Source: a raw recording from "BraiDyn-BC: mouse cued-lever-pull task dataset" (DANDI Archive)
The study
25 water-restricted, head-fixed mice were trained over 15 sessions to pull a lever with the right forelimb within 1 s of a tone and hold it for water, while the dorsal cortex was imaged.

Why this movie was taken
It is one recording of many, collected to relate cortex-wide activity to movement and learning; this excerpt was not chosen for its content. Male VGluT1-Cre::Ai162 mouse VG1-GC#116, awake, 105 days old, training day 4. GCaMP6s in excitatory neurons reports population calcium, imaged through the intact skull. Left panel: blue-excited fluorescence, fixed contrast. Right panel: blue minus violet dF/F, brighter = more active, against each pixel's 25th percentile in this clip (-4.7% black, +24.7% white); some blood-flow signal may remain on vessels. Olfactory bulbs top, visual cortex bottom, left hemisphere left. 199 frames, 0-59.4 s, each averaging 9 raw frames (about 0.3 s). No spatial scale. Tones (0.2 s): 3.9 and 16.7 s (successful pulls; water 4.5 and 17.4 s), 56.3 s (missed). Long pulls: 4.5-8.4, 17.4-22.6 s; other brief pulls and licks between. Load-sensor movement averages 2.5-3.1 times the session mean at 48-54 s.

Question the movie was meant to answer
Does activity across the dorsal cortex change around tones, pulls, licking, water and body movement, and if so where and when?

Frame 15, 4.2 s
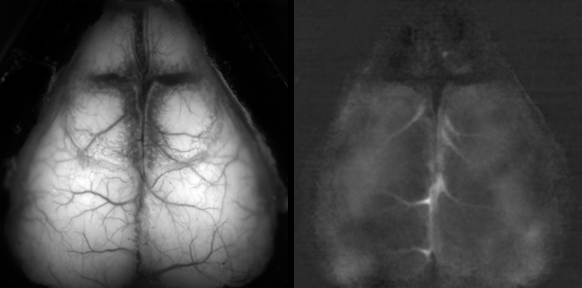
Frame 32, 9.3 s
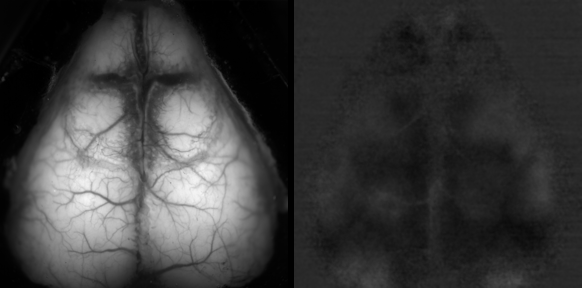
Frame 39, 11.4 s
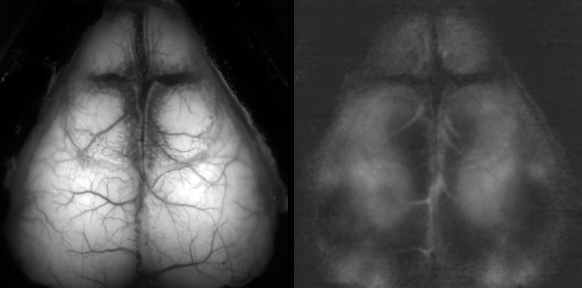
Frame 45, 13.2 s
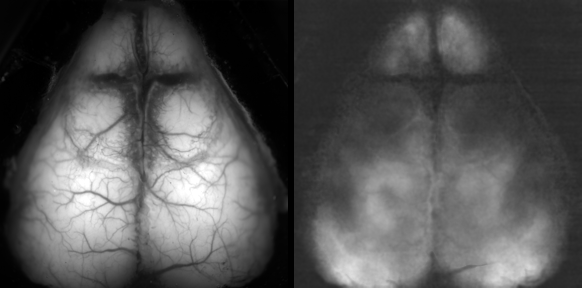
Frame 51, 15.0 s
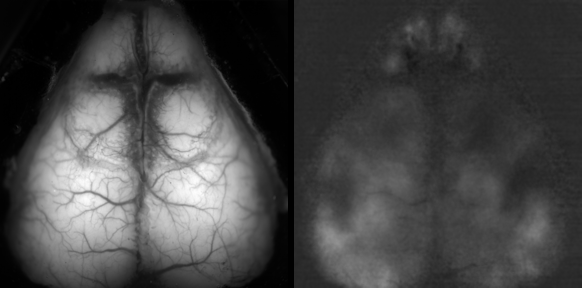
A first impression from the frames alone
Midline veins flare at the start of lick-and-pull bouts but not at the start of the most vigorous body movement. Frames: the veins brighten abruptly at 4.2, 10.5-10.8, 17.1 and 27.3 s, the start of bouts with licking and pulling, then fade while cortical patches persist. At 48.6-52.8 s, with the load sensor at 2.5-3.1 times its mean, there is no flare and the veins are dark against bright tissue. At the licked but missed tone (56.7 s) there is none either. A weaker flare accompanies the brief lick-free pull at 44.7 s. Known: in other mice, veins draining into the sagittal sinus lose haemoglobin at locomotion onset (PMC11931294). Inference: the flare is not a graded readout of movement vigour. It may report a particular act, such as trunk bracing or breath-holding during forelimb effort, that shifts venous blood quickly. If so, it is an unlabelled marker of effort within the corrected signal and could contaminate apparent tone responses. The dark veins may simply look dark against bright tissue, so the firm point is the absence of a flare.

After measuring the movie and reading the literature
Midline brain veins pale when mice pull levers
At the start of many lever-pull bouts, usually the longer ones and often with licking, the large veins along the midline of a mouse's brain brighten within about a third of a second in both light channels, as if briefly losing blood; in one bout of vigorous body movement they barely did.

The midline veins do flare. In 4 of 4 named events the sagittal sinus and its tributaries brighten within one 0.3 s frame, by 3.2 to 4.2 points over their surroundings against a typical frame change of 0.26. The image does not move in plane and shifted masks give little. Two of the four events played no part in drawing the mask.

What limits the interpretation comes first. Breathing, trunk muscle, pressure and pull force were not recorded, so the cause is untested. The absence during vigorous movement rests on one continuous episode in one clip: 0 of 4 onsets at load 2.5 to 3.1 exceed 1 point, and a faint flare is visible at 48 s. The only comparable bout, in a resting mouse, leans the other way.

The signal is probably blood. Violet, estimated by subtracting the corrected panel from blue, rises with blue in the veins, roughly 5% against 11 to 14%. Processing matters: one-to-one subtraction leaves a bright residue because blue changes more, and the authors regress instead. But subtraction cannot create the change, which is present in the blue panel alone. Averaging nine raw frames blurs onset, so I claim no lead over the pull.

It repeats in 4 of 5 other movies; in two other mice, with masks drawn from separate bouts, 22 of 22 held-out bouts rise. Licking is not required, since lick-free pulls in the same mouse reach 5 points.

Pull length matters, imperfectly. In mouse 116, flares exceed 2 points in 17 of 22 bouts opening with a pull of 0.6 s or more, but in 5 of 9 such lick-free bouts and 0 of 9 lick-free taps. With load, movie and licking held constant, duration keeps a correlation of 0.59 and load 0.03; without 48-54 s, 0.51 and 0.22. Against this, a 2.3 s lick-free pull gave only 1.1, neither of two long lick-free pulls in the main movie flared, and in movie 709 lick-free flares follow load (0.67) better than duration (0.39). Unadjusted, load correlates at 0.52 once the vigorous episode is left out. "Not a graded readout of vigour" is therefore plausible, not shown.

The nearest known result is PMC11931294: draining veins lose haemoglobin at locomotion onset, by an amount unrelated to locomotion size. Intracranial pressure also rises before locomotion and with posture changes. What is new is the setting, lever pulls in GCaMP mice, and a provisional dependence on pull type in one mouse. The practical point is that one-to-one corrected signals beside midline veins at pull onset can be vascular. The decisive test is full-rate violet across sessions, matching bouts for load while varying pull length and licking.

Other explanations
1. Displacement or focus. In-plane shift at most 0.08 px and vessel-centred brightening speak against it; axial motion untested. About 5%.
2. Neural calcium near the midline. Follows veins and appears in estimated violet. About 3%.
3. Graded vigour after all. For: raw load rho 0.52 without 48-54 s; within movie 709, lick-free bouts follow load (rho 0.67, p=0.012) and not duration (rho 0.39, p=0.19); movie 791. Against: adjusted load effect near zero, and 0 of 4 onsets flared at load 2.5 to 3.1. Load is a 2 s mean. About 30%.
4. A flare at 48 s masked by rising tissue signal and local blood inflow. Estimated violet vein-minus-ring also rose only 0.69, so at most partial. About 20%.
5. Tone or reward. 2 of 4 named flares had no tone, and many untoned pulls flare elsewhere. About 3%.
6. Licking. For: lick-and-pull bouts are largest (median 4.9 points, n=14); in mouse 130 a flare starts with licks near 45 s, before the pull at 46 s. Against: 0 of 3 lick-only bouts exceed 2 points; lick-free pulls reach 5.2. Contributory; sole trigger about 10%.
7. Resting state of the veins (recent filling, arousal) decides flare size. Flares shrink through the main clip; not tested. About 15%.

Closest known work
Nearest: PMC11931294 (passages opened). In 40 awake mice and 2343 locomotion events, total haemoglobin in large midline draining veins falls early at locomotion onset, its size not correlated with locomotion amount; meningeal veins do likewise. Same: vessels, direction, speed, no simple scaling with movement. Differs: treadmill, optical spectroscopy. Left as new: a similar response at lever pulls in GCaMP mice, and a provisional dependence on pull type.
PMC4181491 (abstract opened): most dural vessels constrict in locomotion (-11.2%).
PMC8802326 (opened): intracranial pressure rises before locomotion, and with small movements and changes in body position.
PMC12119086 (passages opened): haemodynamic occlusion brightens GFP at locomotion onset, with a complex relation to behaviour; sagittal sinus suspected over anterior cingulate.

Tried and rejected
- Displacement: none in plane.
- Licking as a necessary trigger: rejected by lick-free flares in 709 and 706.
- Lead over the pull: only 12 of 43 flare frames ended before the first recorded pull (5 of 21 in mouse 116); not claimed.
- Circular masks in 819 and 858: replaced by split-half masks; 22 of 22 held-out bouts still rise. Every bout there had both licks and pulls, so they cannot separate the two.
- Duration within single movies, lick-free: rho 0.33 (p=0.43, n=8), 0.39 (p=0.19, n=13), 0.81 (p=0.03, n=7); only one of three is significant alone.
- Vein-minus-ring against flare duration of the whole bout: also correlated in mouse 116 movies 4 and 6 but not in the main movie (rho 0.60, 0.53, 0.74; the main movie is the 0.60, p=0.01), so first-pull and whole-bout length are not separated.
- Resting mouse 124 as a clean test: structural mask mixes vessels and midline tissue; ambiguous.

